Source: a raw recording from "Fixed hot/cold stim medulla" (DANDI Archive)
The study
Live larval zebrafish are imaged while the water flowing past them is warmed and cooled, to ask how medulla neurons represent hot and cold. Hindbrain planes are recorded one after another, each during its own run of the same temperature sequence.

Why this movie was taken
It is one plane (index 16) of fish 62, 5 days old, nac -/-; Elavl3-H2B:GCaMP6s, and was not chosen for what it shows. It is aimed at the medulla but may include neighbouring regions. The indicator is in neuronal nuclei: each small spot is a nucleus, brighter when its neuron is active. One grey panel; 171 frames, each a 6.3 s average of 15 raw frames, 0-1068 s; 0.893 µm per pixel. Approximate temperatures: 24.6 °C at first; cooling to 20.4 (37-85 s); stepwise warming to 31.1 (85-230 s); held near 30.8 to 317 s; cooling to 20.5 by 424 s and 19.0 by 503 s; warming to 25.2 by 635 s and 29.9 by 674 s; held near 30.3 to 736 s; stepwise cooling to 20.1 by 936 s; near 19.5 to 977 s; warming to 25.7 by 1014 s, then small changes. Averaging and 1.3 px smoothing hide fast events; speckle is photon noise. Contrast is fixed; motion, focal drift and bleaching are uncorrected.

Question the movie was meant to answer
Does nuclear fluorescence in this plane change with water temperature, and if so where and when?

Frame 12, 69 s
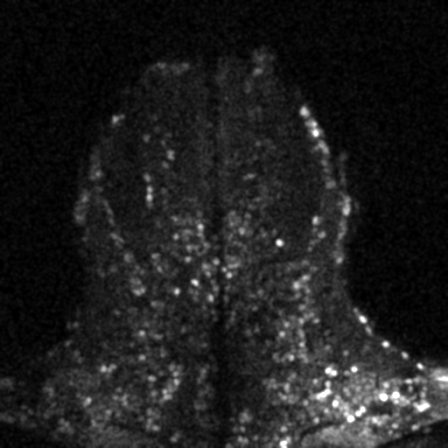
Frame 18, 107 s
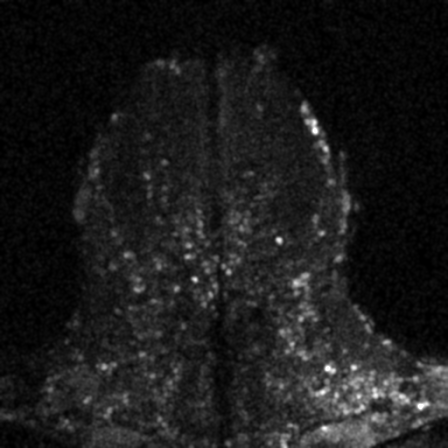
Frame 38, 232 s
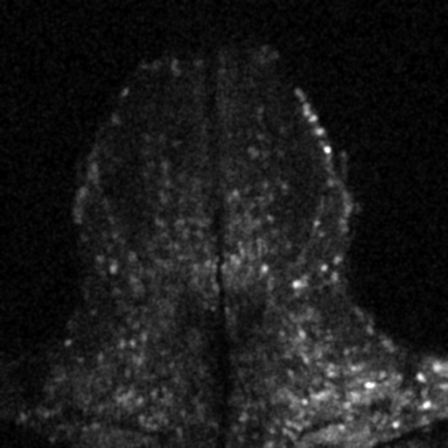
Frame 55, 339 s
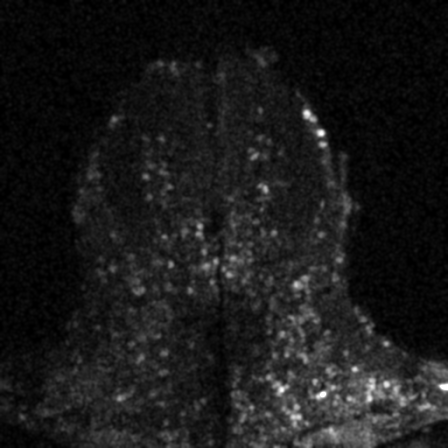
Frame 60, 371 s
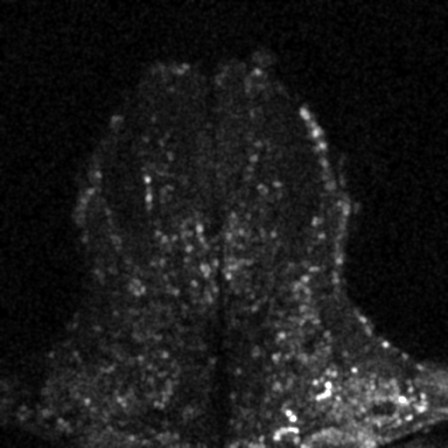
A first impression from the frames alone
Population brightening at the end of each cooling, then fading while the water stays cold. Seen: H2B-GCaMP6s rises in many nuclei as the water nears about 20 °C in all three coolings (about 50-82, 408-427 and 892-942 s). In the second and third it wanes during the cold hold, with much of the layout kept (427 to 452 s; 942 to 974 s). Seen: cooling through 30-24 °C recruits no comparable population. Inference: the cells may need both a cold range and falling temperature, or respond to cold and adapt within tens of seconds. A direct temperature effect on the indicator should persist in steady cold. Doubt: depth also follows temperature, and movement was not recorded.

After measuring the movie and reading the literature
Hindbrain cells signal cooling; many fade in cold
In six planes from three larval zebrafish, many hindbrain nuclei brighten in each cooling towards about 20 °C, and in three of the planes most of those cells lose over half of that rise while the water stays cold, whereas other planes of one fish stay bright.

The decisive tests (a calcium-insensitive marker, depth tracking, tail recording, crossed rates and start temperatures) cannot be run on these files, so the cause stays open. What can be counted is the fluorescence.

When the water cools towards 20 °C, many nuclei in this plane brighten, peaking at 82, 427 and 942 s. Of 652 nuclei, 305, 269 and 324 rise in the three coolings, and 21, 144 and 20 fall. Of 239 cells chosen only from the first and third coolings, 150 rise again in the second, and 108 of those lose more than half of that rise while the water drifts from 20.5 to 19.0 °C. Yet 61 of the 239 are brighter late in the hold.

Two details change. The weaker half is mainly dimmer. And warm-range cooling is not silent: 30.6 to 26.1 °C gives about half the response of 24.6 to 20.7 °C.

Across six movies and three fish the rise is general: 1,159 of 1,368 selected cells repeat it. The fade is not: 725 of 1,159, a majority in fish 72, fish 88 and this plane, a minority in planes 11 and 5 of fish 62, whose planes 5 and 1 show none in the third hold. After regressing out lateral shift, the fade survives here and in fish 72 but vanishes in fish 88, where shift follows temperature. That regression also removes real signal tied to shift, so fish 88 cannot decide.

Averaging 15 frames (6.3 s), smoothing and fixed contrast cannot create rises and fades lasting tens of seconds, but they hide fast events and waves. Imaging a single plane without motion correction could create part of them through focus change.

In this plane static temperature fails, because the signal falls while the water gets colder. Coldness times cooling rate predicts the later half well (test R2 0.88); cold activation with adaptation is close (0.81), and so is cooling rate seen through cold-slowed indicator decay (0.85). A cooling-direction signal is seen; a neural need for both cold and falling temperature is not shown.

The nearest opened paper maps neurons tuned to slow cooling and to colder temperature, the latter mainly in hind- and midbrain, using 22-30 °C stimuli (PMC10310322). Cooling to 11 °C gives a hindbrain calcium surge (PMC8996001). No paper on this dataset was found. What may be new is the breadth of the response near 20 °C, its growth with cold, and the coexistence of fading and sustained planes.

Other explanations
1. Rate-driven activity seen through cold-slowed calcium clearance or indicator decay, with no neural cold gain. FOR: test R2 0.85 main, 0.89 fish 72, 0.86 fish 88, against 0.88 for coldness x rate. AGAINST: still needs a drive tied to cooling; poorer training fit (0.86 against 0.94 main); Q10 sat at its cap of 3 in four movies. About 40 % as the main cause of the range dependence only.
2. Static temperature effect on GCaMP or on steady calcium. AGAINST: static models test R2 0.40-0.63; constant drive with Q10 kernel 0.43-0.53; the main signal falls while the water gets still colder. FOR: could add to the sustained part in planes 5 and 1. About 3 % as the main cause.
3. Non-specific cooling-induced calcium rise (pump failure or spreading depolarisation), as discussed for 11 °C in PMC8996001. FOR: broad, nuclear GCaMP6s, hindbrain. AGAINST: only 18-20 °C, repeats three times, much the same cells, slow ramp. A fast wave cannot be excluded at 6.3 s a frame. About 13 %.
4. Focus or displacement. FOR: 144 fallers in main cooling 2; shift plus time explains 70 % of the fish 88 trace and 55 % in fish 72; the fade in fish 88 does not survive regression. AGAINST: risers exceed fallers in all 18 coolings (narrowly, 100 against 76, in fish 62 plane 1 cooling 1); main and fish 72 fades survive regression; main warm frames at the same y-shift are dim. Lateral shift is only a proxy for depth. About 8 % as the main cause; a likely contributor in fish 88.
5. Swimming, arousal or flow change during cooling. Not recorded; jitter measure uninformative. About 14 % as the main driver; may coexist.

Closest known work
Nearest: PMC10310322 (opened; MINE, eLife 2023). Same: larval zebrafish, nuclear GCaMP6s, two-photon. It reports receptive-field clusters for slow cooling (cluster 4, forebrain-enriched), fast heating rate (cluster 3, hindbrain) and colder temperature (cluster 12, hind- and midbrain), and cites earlier work on neurons computing the rate of temperature change. Differs: laser heating set to 22-30 °C, random waves, 10 s history; no cooling to 19-20 °C or long cold hold. Left as new: how broad the hindbrain cooling response is near 20 °C, its growth with cold, and the mix of fading and sustained planes.
PMC8996001 (opened; Leyden 2022). Same: gradual cooling of 5-7 dpf nuclear-GCaMP6s larvae gives a calcium surge in hindbrain and pretectum. Differs: 11 °C for anaesthesia, read as a possibly harmful wave; the passages read have no rate or adaptation analysis.
PMC12151342 (opened): mixed-selectivity neurons, 3 °C range; passages found did not describe cooling responses.
PMC5025543 (opened): water brought to 18 °C as aversive stimulus; behaviour and cortisol only.
PMC7468449 (opened): mammalian cold-channel review; lists Ran et al. 2016, which was not readable; phasic cold coding there is recalled, not tested.
Haesemeyer et al. 2018: not opened; known only through PMC10310322.

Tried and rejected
Static temperature, static threshold, pure rate, linear temperature plus rate and high-pass models: worse in the main movie (test R2 0.40-0.71, against 0.88). Power-law rate or high-pass: 0.76. Cold-slowed decay with a rate drive: NOT rejected. Displacement: shift regression and matched-shift frames; not excluded for the fade in fish 88. Sharp cold threshold: not supported. 'Warm-range cooling recruits nothing comparable': softened to a graded effect. Fade as a general property of all planes: rejected. Fish 88's last cooling (about 29 to 25 °C in 34 s) gave no rise, but it followed brief warming, so it is not a clean test. Swim test by jitter: uninformative. Travelling wave: not testable. The regional printout in a check was cut off; a check replaces it.

